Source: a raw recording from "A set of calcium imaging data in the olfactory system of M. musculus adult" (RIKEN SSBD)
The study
In vivo two-photon GCaMP imaging of the adult mouse olfactory system (sensory neurons, their axon terminals in glomeruli, mitral/tufted cells), comparing activity during nasal airflow and during odors at several dilutions.

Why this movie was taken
It is one trial of a series pairing valeraldehyde or benzaldehyde (1:100) with periodic or continuous airflow; another trial has the same caption. Here: valeraldehyde, periodic airflow, one artificial sniff per 0.6 s. Odor, dilution, airflow and target (mitral/tufted dendrites in glomeruli) are inferred; GCaMP variant is not recorded. Both panels show the same 509 x 24 µm strip, 0.66 µm per pixel. Top: fluorescence (gray, lightly smoothed, fixed contrast). Bottom: dF/F against the 47-52 s mean (4 µm blur, detector offset not subtracted): black no change, red +30%, yellow +80%, white +150% or more, blue -25%, cyan -50%. 207 frames, 0.106 s apart, each the mean of 3 scans, covering 47.0-68.8 s of a 76 s recording. No stimulus or breathing trace exists; odor onset near 54 s is an estimate from sampled trials, and offset is unknown. No motion or bleaching correction.

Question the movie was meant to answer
Does fluorescence along the strip change with the artificial sniffs or around the estimated odor time, and if so where, when and in which direction?

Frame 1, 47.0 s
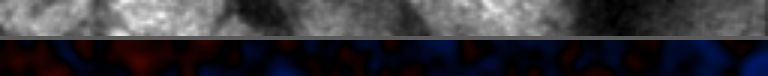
The strip most likely crosses a row of olfactory bulb glomeruli, where the axons of sensory neurons sharing one odorant receptor converge onto mitral and tufted cell dendrites. Glutamate from those axons depolarises the dendrites and lets calcium in, and GCaMP reports this with a lag. Periglomerular and short-axon cells restrain both sides of the synapse, so a glomerulus can be excited or suppressed. In other work, sensory neurons also respond to airflow itself, so sniffs without odor can drive the bulb. The trial asks how a presumed valeraldehyde pulse changes activity already paced by artificial sniffs every 0.6 s.

About five patches of labelled neuropil, many some 70-100 µm across as expected for glomeruli, are separated by darker gaps that are probably cell-body shells or vessels. I number them 1 to 5, with 5 the dim one beyond the widest gap. Their different resting brightness could reflect expression, depth or calcium, so it does not rank activity.

The system is in its pre-odor state: 1 and 2 sit slightly above their baseline mean, and 5 and the adjoining gap slightly below. Such weak, patchy deviations could be sniff phase, spontaneous activity or noise, which one frame cannot separate; low signal exaggerates them in dim tissue.

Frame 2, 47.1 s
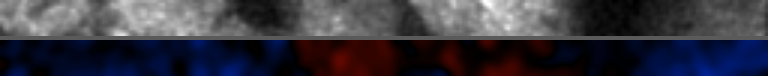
The glomeruli are probably fluctuating as separate units, each at its own point in ongoing sniff-paced or spontaneous activity. Within 0.1 s, patches 1 and 2 slip from slightly above their baseline mean to slightly below, while 3 rises across almost its whole width and 4 rises more patchily. Patch 5 sinks a little further, and more evenly.

The changes largely follow the neuropil boundaries. This weakens independent pixel noise as the full explanation and fits the anatomy: dendrites within one glomerulus share sensory input and are coupled, so their calcium should move together, while neighbours served by other receptors can differ in sniff phase.

The drop in 1 and 2 is quick, but it removes only about 4-6% of resting fluorescence. If the dendrites carry ongoing calcium, ordinary GCaMP decay could shed that much in one frame, so speed alone does not mark it as an artefact, though slight focal movement may contribute. A sniff rhythm would have to repeat about every six frames.

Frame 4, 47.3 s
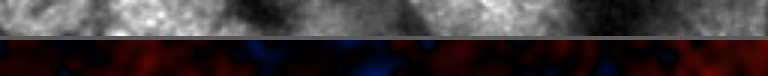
Glomerulus 5 shows the most plausible calcium rise so far: its neuropil climbs from below its baseline mean, through a mixed state near zero, to slightly above it in 0.2 s. That stepwise, fairly uniform gain would suit sensory axons releasing glutamate onto coupled dendrites during one artificial sniff, but the tissue is dim and one upswing cannot establish a rhythm.

Glomeruli 1 and 2 also recover to just above baseline, 2 slightly later than 1, while 3 loses its small excess and 4 peaks briefly before weakening. The dip in 1 and 2 lasts about 0.3 s. A glomerulus paced every 0.6 s would spend about that long below its own mean, so the quick high-low-high sequence fits sniff pacing. Neighbours are also at different points of the cycle, which keeps the reading of separately phased units open. Noise or a slight focal shift could still contribute. No glomerulus yet shows a sustained response, as expected before odor.

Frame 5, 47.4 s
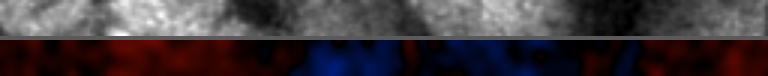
Glomerulus 3 is losing calcium signal as a unit: it was above its baseline mean at 47.1 s, near zero at 47.3 s, and is now below it across most of its width, with its raw fluorescence dimming too. Glomerulus 4 follows more weakly and patchily, while 2 rises more evenly above its mean and 1 and 5 stay slightly positive.

The fall of about 12% over 0.3 s takes half a 0.6 s sniff cycle, and GCaMP decay could follow it. It could be mitral and tufted dendrites relaxing between artificial sniffs as sensory input wanes, with 3 and 4 roughly out of phase with 2 and 5. Inhibition by periglomerular or short-axon cells could deepen the dip, but nothing here isolates it. A slight focal tilt could also dim some glomeruli while brightening others. The deviations remain well below 25%, so this is still pre-odor fluctuation; a sniff rhythm would need 3 to recover over the next few frames and then fall again.

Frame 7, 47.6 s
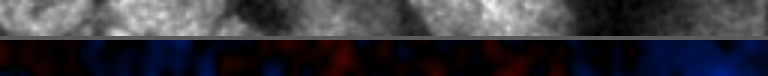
Glomeruli 2 and 5 are now at the low end of a possible cycle, while 3 and 4 recover. The calcium signal in 5 falls in two steps, from above its baseline mean through near zero to fairly uniformly below it, about 0.5 s after its previous low at 47.1 s. Glomerulus 2 also returns low, though mostly in one 0.1 s step, and 1 fades toward zero. Glomerulus 3 stays low for another frame, then becomes patchily positive, as does 4.

This partial recovery of 3 meets half of the earlier test and strengthens the case for a rhythm near the 0.6 s sniff: sensory drive could reach these glomeruli at different phases, with dendritic calcium clearing between sniffs. One cycle remains weak evidence. The fall of about 8% in one frame in 2 would fit GCaMP decay if its dendrites hold a standing calcium level between sniffs. The neuropil does not slide sideways with these changes, but a small breathing-linked focal shift could also make neighbours brighten and dim in opposition. Deviations remain small, with no sustained response before the estimated odor time.

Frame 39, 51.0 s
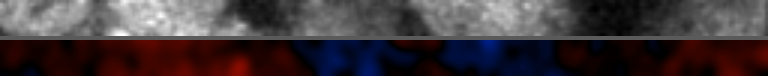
The glomeruli now show a convincing rhythm near the 0.6 s sniff period, in two opposed groups. Over the latest cycle, 2 and 5 fall from above to below their baseline means and rise again by 51.0 s, with 5 leading 2 by about 0.1 s and 1 following weakly. Glomeruli 3 and 4 do the reverse. This is the same grouping seen around 47.5 s, so it has persisted for several cycles and weakens the case for random noise.

Airflow probably drives sensory axons at each sniff, while receptor-specific delays and inhibition by periglomerular or short-axon cells set each glomerulus's phase. Glomerulus 2 drops over about 0.2 s but recovers mostly within 0.1 s, which fits calcium entry followed by slower GCaMP decay. Glomerular outlines stay in place, arguing against large sideways movement, though rhythmic focal shift could still produce opposed signs.

Deviations remain modest and alternate around baseline, so the tissue still shows no sustained odor-like response.

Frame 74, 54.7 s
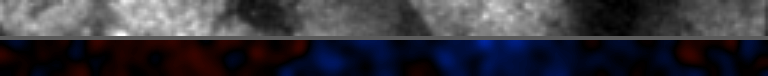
The glomeruli are still following the sniff-period rhythm, with no clear odor response by 54.7 s, about 0.7 s past the estimated onset. The groups have not changed. Glomeruli 2 and 5 dip below baseline while 3 and 4 rise at 54.3 s, and the pattern has reversed by 54.6 s. Glomerulus 5 still leads 2 by about 0.1 s, and 1 follows 2 weakly. Deviations remain modest in both directions, with no added plateau or lasting suppression.

Valeraldehyde may not have reached the epithelium yet, the onset estimate may be late or early, or these glomeruli's receptors may bind it poorly.

In this cycle, 2 takes about 0.2 s both to fall and to recover, so the fast-rise, slow-decay shape noted at 51.0 s is not consistent. That weakens its support for calcium entry and GCaMP decay. Airflow-driven input remains plausible, but a rhythmic focal shift could also produce these nearly symmetrical, opposed swings.

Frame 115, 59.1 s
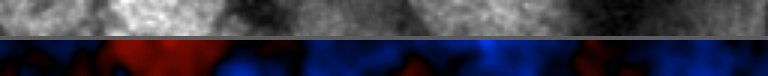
The glomeruli give a strong, divided odor-like response that began at about 54.9 s. Glomerulus 4 jumps from near baseline to about 20% above it within 0.1 s, peaking near 25% at 55.0 s. It then fires one calcium pulse per sniff, with peaks falling to about 8% by 58.6 s and troughs sinking below baseline. Valeraldehyde probably drives its sensory axons with each sniff while the drive adapts. In other work, glomerular habituation to longer odor exposure arose mainly in the sensory neurons (PMC4585128). The late dips between pulses explain why 4 looks low at 59.1 s.

Glomerulus 5 rises with 4 to about 14%, then returns to its baseline mean with smaller swings than before. Glomerulus 2 responds more slowly: it gains on the first odor sniff, reaches about 20% on the second, and holds a mean near 12% with its sniff rhythm riding on top. Glomerulus 3 sinks about 10% below baseline within 1 s and loses most of its sniff swing, so airflow input to its dendrites is probably blocked or reduced. Imaging of glutamate in mouse glomeruli found that such suppression usually accompanies weaker sensory release and gave little evidence for lateral inhibition (PMC8059884). Glomerulus 1 barely changes.

Opposite signs confined to single glomeruli argue against bleaching. Glomerulus 4 now peaks almost with 5, where before odor it peaked about 0.2 s earlier, so odor drive has taken over its timing.

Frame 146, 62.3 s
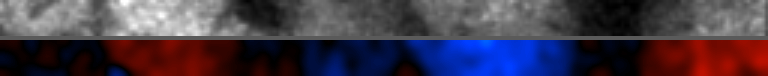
Several glomeruli switch state together between about 60.7 and 61.5 s, which probably marks the end of the valeraldehyde pulse. Glomerulus 4 gives its tenth and last sniff-locked pulse at 60.4 s, only about 4% above baseline. It misses the next one, drops to about 15% below baseline by 61.0 s, and lies 19-26% below across its width through the latest cycle. A drop this deep implies that its dendrites carried ongoing activity before odor. Odor pulses had kept lifting 4 while a suppressed state built up beneath them, as its deepening troughs showed. Adapted sensory axons that no longer answer airflow, or lasting inhibition by periglomerular or short-axon cells, would both leave it silent once odor is gone.

The other glomeruli change sign too. Glomerulus 3 stays about 9% below baseline until 61.3 s, then returns to its mean and regains its sniff swings. Glomerulus 5 rises sharply at 61.0 s and soon reaches 20% above baseline on each sniff, double its odor-period swing, with a fast rise and slower fall. Glomerulus 2 holds its raised mean until 61.2 s, then begins to decay. Elsewhere, mitral and tufted dendrites in mouse glomeruli show responses after odor offset that invert those during odor (PMC13066794), which 4 fits best. Slow focal drift would not change several glomeruli in different directions within a few sniffs.

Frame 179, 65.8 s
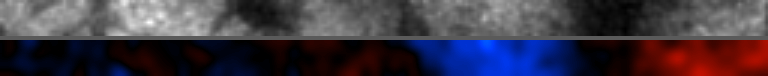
The glomeruli keep an after-effect of the probable odor pulse, and each recovers at its own rate. Glomerulus 4 remains strongly suppressed across its width, but its mean eases from about 22% below baseline to about 19% below. Glomerulus 2 loses its raised mean gradually, from about 5% to near zero by 65 s, and again swings around baseline. A tail that long outlasts normal GCaMP decay, so lingering odor in the mucus or persistent dendritic activity probably feeds it. A small spot at the edge of 2 that stays below baseline hints at slight tissue drift, and bleaching could help lower 2.

Sniff pacing persists. Glomerulus 5 keeps its enlarged swings, reaching about 15-20% above baseline, falling over about 0.3-0.4 s to just below it and rebounding within 0.2 s, with 2 peaking about 0.1 s later. Stronger airflow-driven input, or less inhibition on 5, could produce this. Glomerulus 3 is back to its pre-odor swing and timing, peaking as 5 reaches its low, so whatever silenced its airflow response has lifted. Glomerulus 4 is deepest at that same moment, so some sniff modulation survives within its suppression, now opposed to 3, its pre-odor partner. Its own peak has moved close to that of 2, as if the airflow input that paced it before odor is still missing.

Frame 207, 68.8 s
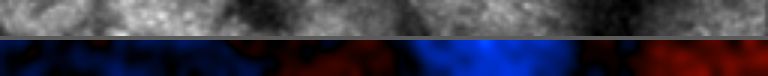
The glomeruli end the movie in divergent states that still follow the sniffs. Glomerulus 4 is slowly recovering but stays suppressed, its mean about 17% below baseline and swinging between about 14% and 21% below. Eight seconds after the drop, most of the deficit remains, which favours lasting inhibition or adapted sensory input, both far slower than GCaMP decay. Its calcium is least reduced as 2 peaks near 68.4 s and deepest as 3 peaks near 68.7 s, repeating its reversed phase. The dark gap between 3 and 4 barely follows the sniffs, so light scattered from neighbours is unlikely to supply the whole residual rhythm. The odor may instead have removed one timed input and exposed another.

Glomerulus 5 remains mostly above baseline, with swings larger than before odor but slightly smaller than at 62-63 s. It falls over about 0.3 s from 68.3 s, then rebounds within 0.1-0.2 s, again fitting sniff-driven calcium entry and slower decay. Glomerulus 2 lags it by 0.1 s, with its raised mean still absent. Glomerulus 3 keeps its restored rhythm, and 1 sits about 2% low, as mild bleaching would leave it.

Sniff pacing is therefore well supported throughout, while linking the changes in 2, 3, 4 and 5 to odor remains an inference from their shared timing without a stimulus trace.

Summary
In these presumed glomeruli, sensory axons excite mitral and tufted dendrites, local interneurons restrain both, and GCaMP reports dendritic calcium with a lag. From 47 to 54.8 s every glomerulus follows a 0.6 s rhythm, with 3 and 4 nearly opposed to 2, and 5 just ahead of 2. At about 54.9 s glomerulus 4 jumps roughly 25% above baseline, then gives ten sniff-locked pulses that weaken to 4% by 60.4 s, probably through sensory adaptation or growing inhibition. Glomerulus 5 rises briefly with it. Glomerulus 2 climbs over two sniffs to a plateau near 12% that lasts until 61.2 s. Glomerulus 3 sinks about 10% and nearly loses its rhythm until 61.3 s. From about 60.7 s, probably odor offset, 4 falls to about 25% below baseline, 3 recovers, 5 doubles its odor-period swings, and 2 decays over about 4 s. By 68.8 s, 4 has recovered only to about 17% below. Glomerulus 1 changes little. These percentages are minimum estimates, because detector offset was not subtracted.

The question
Yes, in both respects. Fluorescence follows the sniffs throughout, by up to about 8% either side of the mean before odor. In a trial of the same strip with continuous airflow this resting rhythm is absent (below 0.5%), so it depends on periodic airflow. Around the estimated odor time, 4 and 5 go up at 54.9 s, 2 goes up from 55.2 s and 3 goes down from about 55.1 s. A second trial with the same caption repeats this sequence, starting about 0.4 s earlier, and repeats the fall of 4, recovery of 3 and larger swings of 5 near 60.3-61 s. The odor pulse therefore probably lasts about 6 s. Without stimulus or airflow traces, odor cause, offset and true sniff phase remain inferred. The neuropil does not shift sideways enough to explain the changes; a sniff-locked focal shift is harder to exclude.

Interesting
1. Glomerulus 4 switches from adapting excitation to lasting suppression within about 0.5 s of its last pulse. Its troughs deepen during odor, so suppression seems to build under the pulses and be unmasked at offset. I am confident of the sequence, which recurs in two other valeraldehyde trials, but not of the cause. Inverted responses after odor are known in mouse glomeruli (PMC13066794). Record odor with a photoionisation detector, vary pulse length, image sensory terminals, and block GABA receptors.

2. Glomerulus 3 loses most of its airflow rhythm during odor and regains it within about one sniff afterwards. Valeraldehyde may block its receptor or suppress its sensory terminals. Glutamate imaging elsewhere favours reduced sensory release over lateral inhibition (PMC8059884). Moderate confidence. Image glutamate and calcium together in 3, and test a dilution series.

3. After odor, 5 swings more strongly with each sniff. Release from inhibition by the silent glomerulus 4 is possible, but after benzaldehyde the swings of 5 enlarge even more while 4 falls less, which weakens that idea. Low confidence in cause. Vary sniff rate after odor, and silence or stimulate 4 optogenetically.

4. Glomerulus 4 keeps sniff modulation while suppressed, but opposed to 3, its earlier partner. One timed input may be lost and another exposed; scattered light looks too weak to explain all of it. Moderate confidence. Log airflow, and compare with a calcium-insensitive label.

